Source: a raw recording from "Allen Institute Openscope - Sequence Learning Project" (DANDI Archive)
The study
Head-fixed mice on a running wheel passively watch three 2 s natural movie clips (A, B, C: greyscale close-ups of mice and their surroundings) while a multi-plane two-photon microscope images four visual cortical areas at two depths each. It asks whether cortical neurons come to predict a learned sequence, and whether this is common to several areas.

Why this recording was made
It is one of many, not chosen for what it shows, and may be uneventful. It comes from a training session (no earlier one on record), 33 min in, repeats 330-340 of 500 of the fixed order A-B-C. Awake female mouse 677038, 102 days old, Cux2-CreERT2;Camk2a-tTA;Ai93(TITL-GCaMP6f); anteromedial visual cortex, 251 µm deep. GCaMP6f in upper-layer excitatory neurons brightens when a cell fires. Left: fluorescence. Right: same field as dF/F against each pixel's median in this clip, black 0% to white +51%; flickering speckle is noise. 142 frames over 59.26 s, 4 raw frames averaged into each; 1.21 µm per pixel; motion-corrected and smoothed; fixed contrast. Clips run back to back (C at 0.8 s, A at 2.8 s, B at 4.8 s, and so on). Running speed is listed as 0 throughout. The view may be rotated or mirrored.

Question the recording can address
Which cells, if any, change in brightness, when, and is there any relation to the clips?

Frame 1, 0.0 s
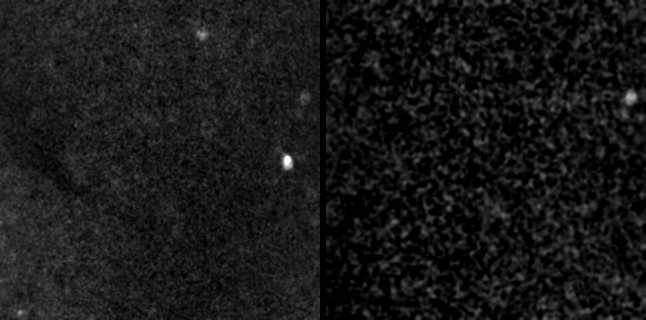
Excitatory neurons of the upper layers in anteromedial cortex, a higher visual area, are being watched through their calcium. When one fires, voltage-gated channels admit calcium, GCaMP6f binds it and brightens within tens to hundreds of milliseconds, then fades over several hundred more, so brief bursts outlast the spikes themselves. These cells receive drive from primary visual cortex, thalamus and other cortical areas, and local inhibition usually keeps their firing sparse. After more than 300 repeats of A-B-C, the question is whether any cell follows a particular clip, or its expected place in the order.

The network is mostly quiet now, a little over a second into clip B. Only a few somata stand out from dim neuropil, and a dark oblique band is probably the shadow of a blood vessel. One faint cell near the edge of the field is clearly above its own median in dF/F, so it is probably firing or has just fired. Its much brighter neighbour shows no dF/F excess: its fluorescence is near its usual level, which could mean strong indicator expression, persistently high calcium or an unhealthy cell. The enlarged region holds only speckle, with no convincing active soma. One frame cannot link the active cell to clip B.

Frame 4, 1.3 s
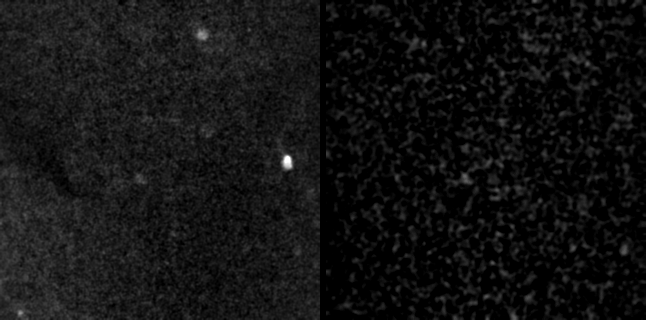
Activity passes between a few sparsely firing neurons as clip B gives way to C. The cell at the field's edge that was active at the start loses its dF/F excess by 0.4 s, as expected if firing stopped and calcium was pumped and buffered away, releasing GCaMP6f. By then a second neuron, farther along the same edge, is bright. It stays bright at 0.8 s and is nearly back to its median by 1.3 s, so it probably fired a short burst. A third cell, mid-field, rises weakly at 0.4 s, peaks at 0.8 s and leaves only a trace.

Both rises begin before C starts at 0.8 s, so they could reflect late-B images, anticipation of C or spontaneous firing; only repeats can separate these. The mid-field cell's peak falls at the transition, where 0.4 s averaging blurs its timing. The steadily bright soma does not change, which argues against a large focus shift.

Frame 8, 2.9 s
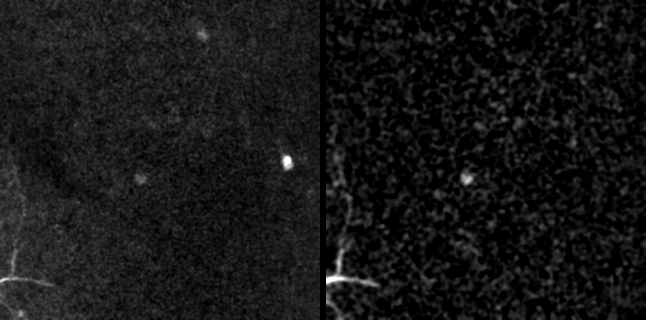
A neuron whose cell body lies outside the field fires late in clip C, and its calcium outlines a branching process that was invisible at rest. A first stretch shows faintly at 2.1 s, and by 2.5 s the branches are bright together. Their taper and forking suggest dendrites, probably loaded by a burst of back-propagating spikes, although a local dendritic calcium spike or an axon is possible. By 2.9 s the thinner distal branches have faded more than the thick base, consistent with faster clearance where surface is large relative to volume, or with a stronger signal at the base.

The mid-field neuron fires again: it is lost in speckle at 1.7 s, rises at 2.1 s, peaks at 2.5 s and is declining at 2.9 s. A neighbouring soma brightens weakly only at 2.5 s. All these rises precede A at 2.8 s, so A cannot have evoked them. Late-C images, expectation or shared spontaneous drive remain possible. The mid-field cell's two bouts, near the ends of B and C, argue against strict preference for one clip.

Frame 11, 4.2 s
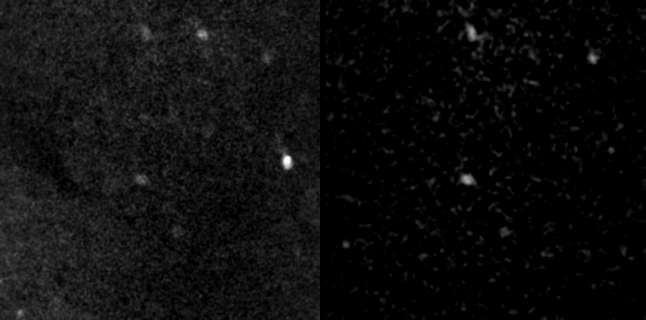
The mid-field neuron fires again about half a second into clip A. It was fading at 2.9 s, then reached its strongest dF/F so far at 3.4 s, which needs new calcium entry and so probably more spikes. It stays moderately active at 3.8 and 4.2 s, so its activity is not confined to clip endings, as its earlier bouts might have suggested.

A second soma, silent at 2.9 s, rises at 3.4 s, peaks at 3.8 s and is falling by 4.2 s. Its rise follows A's start, so an A-evoked response is possible, but one pass cannot exclude chance. Another soma brightens only at 4.2 s, with a weaker one mid-field. The background dips in that frame by a similar amount over vessel shadow and tissue, as stray light from a darker screen image would; it cannot create these local rises.

The branching process shrinks to its thick base by 3.4 s and is lost by 3.8 s, as expected if its cell stopped firing and calcium was cleared.

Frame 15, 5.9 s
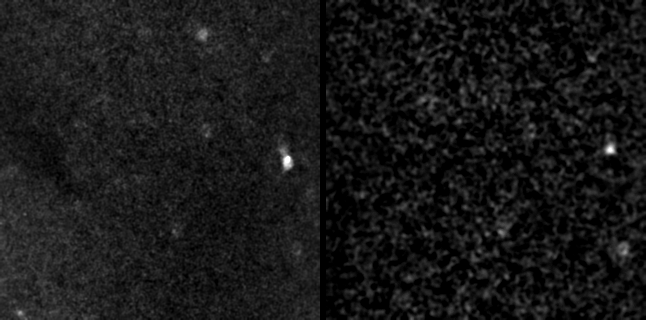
A small source touching the steadily bright soma gains calcium and holds it into clip B. It is a trace at 4.2 s, clear at 4.6 s and stronger through 5.0 to 5.9 s. Because GCaMP6f would fade within this time after one brief burst, repeated firing is likely. It lies over the base of that soma's main dendrite, about 17 µm from the soma's centre, so it may be a dendritic segment, but its rounded outline suits a separate neuron better. It is not the cell active at 0.0 s, which lies nearly 70 µm away, and its rise begins before B starts at 4.8 s, so B did not trigger it.

The whole field brightens by about 5% from 5.5 s, early in B. Vessel shadow, neuropil and strongly labelled soma rise by about the same amount, as stray screen light would; a calcium response should be weaker in the vessel. Such light cannot produce the local source.

The mid-field neuron falls to a trace by 4.6 s, and the soma that rose at 4.2 s fades by 5.0 s. Another soma brightens weakly near B's onset and lingers in the raw signal. A ring-shaped soma appears at 5.9 s, its nucleus probably excluding GCaMP6f.

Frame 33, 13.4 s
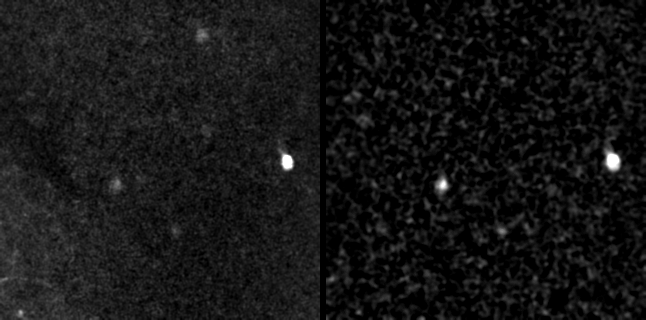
The steadily bright neuron fires a strong burst half a second into clip B, and calcium fills its soma and a radiating set of dendrites. The tree is lit at 11.3 s, brightest at 11.8 s and already shrinking at 12.2 s. By 13.4 s, early in C, the dendrites have cleared while the larger soma stays elevated, as slower clearance there would predict. This healthy-looking response weakens my earlier suggestion that the cell was unhealthy. The soma is already about 10% up at 10.5 s, before B starts at 10.8 s, and it was near its median in the two earlier B passes, so B need not have caused the burst.

The small source beside it is active from 9.2 s, before the soma rises, so it is more likely a separate neuron. Its activity during A weakens any link to B.

A process from another cell, probably centred at or beyond the field's edge, lights up in A from 9.2 to 10.1 s. At 12.2 s one apparent dendrite follows the same path, so overlap is possible.

A lower mid-field soma is strong from late C into A and again mid-B, with a dip around B's onset, showing no clip preference. A left mid-field soma first brightens at 10.5 s, in late A, then climbs through B to peak near 13.0 s in C.

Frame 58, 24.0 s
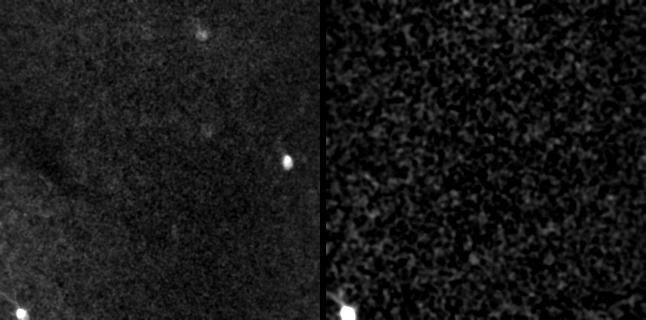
A neuron at the field's corner fires hard in clip B, probably in a burst strong enough to carry calcium from its soma into an attached dendrite. It brightens modestly early in C at 19.3 s and returns to its median by 20.2 s. After at most a trace at 22.7 s, just before B, it is clear at 23.1 s and far stronger at 24.0 s, so spiking probably continued or intensified. At 18.1 s, a similar point in the previous B, it was near its median, so this is not a reliable B response.

The branching process seen at 2.5 s lights up again at 14.3 s, also late in C, with base and thin arms bright together and only the base left at 14.7 s. One cell is therefore probably active near the end of two C passes.

The steadily bright neuron clears its burst slowly: its soma falls through 14 to 16 s, keeps a trace near 18 s and shows no excess at 24.0 s, with no new burst in either B pass.

An upper soma, probably the one active in A at 3.8 s, brightens around C's onset (18.9 to 19.3 s) and fades by 20.2 s. The lower mid-field soma recurs weakly with an edge cell at A's end (22.7 s). Sparse, changing participation fits spontaneous or variable drive, though clip-related firing remains possible.

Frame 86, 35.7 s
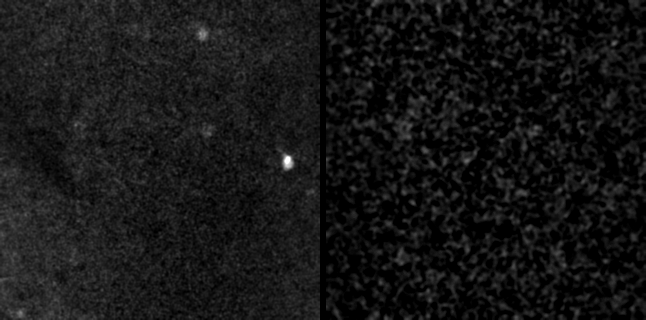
The off-field neuron probably fires twice here, loading its branching process with calcium in clip C and again in A. The process is faint at 31.1 s, just after C starts at 30.8 s, bright at 31.5 s and fading through 31.9 to 32.8 s. At 33.2 s, soon after A starts, its base and far branches flare more strongly than before; only the base remains at 33.6 s and all is gone by 34.5 s. The second rise needs new calcium entry, so this is renewed firing rather than slow decay, and the base clears last. The process occupies the same place as at 2.5 and 14.3 s, both late in C, but it was silent at 19.3 to 20.2 s in C and now fires in A, so it does not report C alone.

A short nearby process is active at 31.1 s, and a soma near it brightens only at 32.8 s, so their link is uncertain. A top-field soma is clear only at 26.1 s, in C, and a diffuse patch near the vessel at 26.9 s is probably neuropil or fine processes.

The corner neuron's burst outlasts B, fading through 25.2 s in C; it shows no excess at 29.8 or 35.7 s, further evidence against a reliable B response. An upper soma active early in B, at 29.4 to 29.8 s, is silent at the matching point, 35.7 s, when the sampled cells are again quiet.

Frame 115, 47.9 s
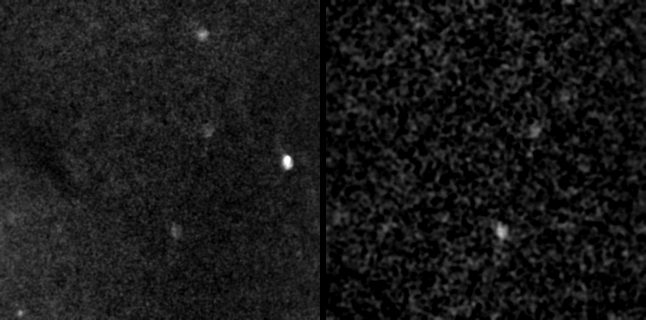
Several neurons fire in turn across C, A and B, each crossing clip boundaries. The corner neuron bursts in C, peaking at 38.2 s, and stays partly active through A until about 42.0 s in B, so its calcium in B is not a fresh B response. The off-field neuron's branching process lights up just after A starts at 38.8 s. It is bright from 39.1 to 39.9 s, and mainly its base remains at 40.3 s; holding that level for nearly a second probably takes repeated spiking.

A left mid-field soma, the one that burst around 13 s, rises at 40.3 s, before B starts at 40.8 s, and peaks at 41.2 s with a dendrite attached. The small source beside the bright soma is active at 41.2 to 42.0 s, while that soma does not join. Neither is active at the matching points, 35.7 and 47.9 s.

The lower mid-field neuron, weak at 43.7 s and lost at 44.1 s, fires strongly at 44.6 s, just before A begins at 44.8 s. It falls by 45.4 s, recovers at 45.8 s and stays elevated through 47.9 s in B, again implying repeated firing. At 42.0 s, a similar point in the previous B, it was silent, so B alone does not drive it.

A nearby soma peaks at 44.1 s in C, leaving a trace by 45.0 s, while a lower-left soma is clear only at 46.2 s. Participation still varies between repeats.

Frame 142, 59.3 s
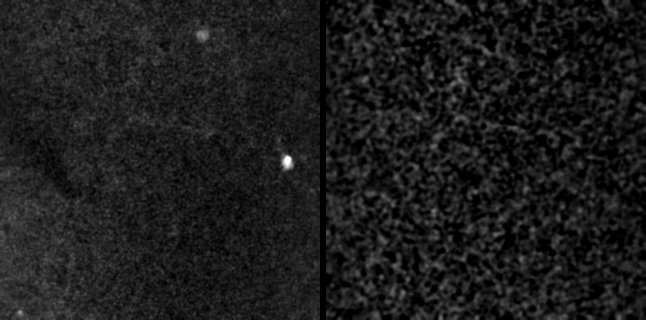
A neuron probably just outside the field fires hard in clip C, loading its branches with calcium at the field's edge. The tree is silent at 54.6 s, weak at 55.1 s just after C begins at 54.8 s, and strong from 55.5 to 56.3 s, base and branches alike. Mainly the base remains at 56.7 s, and the signal is gone by 58.0 s. The same tree also lights at 50.0 s in C and 51.3 s in A. It has now fired in five C passes and three A passes but in no B pass, so a preference for C and A over B is worth testing, although the timing varies and other passes lacked it. A faint patch beside one branch reappears alone at 58.4 s, so it may be a separate soma.

Before this, the mid-field neuron of the first seconds fires again at the end of B: silent at 54.2 s, very bright at 54.6 s and nearly lost by 55.5 s. It also fired near B's end at 0.8 s and around 12.6 to 13.0 s, but not in most passes.

The lower mid-field neuron fires again during C, and the small source beside the bright soma from late C into A, so neither keeps to one clip. Single edge somata brighten briefly at 48.8 and 49.2 s in C, and one near the tree at 51.7 to 53.0 s. A source at the lower edge peaks late in A at 58.4 s. At 53.4 and 59.3 s, both early in B, the somata are quiet, showing no consistent response to B's onset.

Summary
Upper-layer excitatory neurons in anteromedial cortex show sparse, irregular activity here, probably because inhibition holds most below threshold. Spikes admit calcium, which GCaMP6f reports as transients outlasting the spikes. From 0 to 6 s a few somata take turns; one mid-field neuron fires around the ends of B and C, in A, and again at 13.0 and 54.6 s. A neuron probably outside the field repeatedly loads the same branching process with calcium, at about 2.5, 14.3, 31.5, 33.2, 39.5, 50.0, 51.3 and 56 s. The bright soma fires its only large burst from 11.3 s, filling its dendrites, and takes several seconds to recover. The small source beside it is active on and off from about 2.5 to 13 s, then near 41 and 56 s. The corner neuron fires at 19.3 s, from 23.1 to 25.2 s and from 37.8 to 42.0 s. At 35.7 and 59.3 s the sampled somata are quiet. The whole-field background also rises and falls with the clips, highest early in B.

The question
Partly. Cells clearly change: the branching process (2.5 to 56 s), the bright soma (11.3 s), a left mid-field soma (13.0 and 41.2 s) and the corner neuron (24.0 and 38.2 s). The one strong relation to the clips is the background: clip and moment within it explain about 70% of its variance. It is probably mostly stray screen light, since it adds about the same amount to vessel shadow, neuropil and bright soma. In another session of this mouse, with random order, the same profile follows each clip and is flat during grey, so it reflects the image, not expectation. No soma shows a reliable response: most skip most passes, and firing often crosses clip boundaries. The branching process is the best candidate. It fires in five C passes and three A passes but in none of the B passes; shuffling timing within each A-B-C cycle gives a clip this quiet about 1% of the time, which is weak evidence for one cell picked from about two dozen. Silence is also uncertain, because single spikes are usually missed in population imaging of GCaMP6 transgenic mice [PMC8060029]. About ten passes cannot test rare responses, and a fixed order cannot separate image from expectation.

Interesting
1. The bright soma's calcium falls gradually, from above 50% at 13 s to about 13% at 16 s, with a trace until nearly 20 s, longer than I would expect after one brief burst in GCaMP6f. Continued spiking, strong indicator buffering or impaired clearance could explain this. I am confident of the slow decay, not its cause. Cell-attached recording with imaging would decide.

2. The small source is active from about 9 s, before its bright neighbour rises weakly at 10.5 s and bursts at 11.3 s, but it fires at other times while that soma stays near its median. It is probably a separate neuron, though it lies over the base of the soma's main dendrite, so local dendritic calcium spikes are possible. The order may be coincidence. A z-stack would show whether they join; stimulating one alone would test coupling.

3. In the off-field tree, thin branches lose calcium before the thick base. Across six falling phases (2.9 to 56.7 s), the base keeps about 43% of its signal 0.4 s later and the thinner arms about 20 to 30%. This probably reflects faster clearance at high surface-to-volume ratio, though a slower decay near the unseen soma or branches slightly out of focus could contribute. Faster volumetric imaging including the soma would measure decay by branch diameter and test the apparent silence in B.

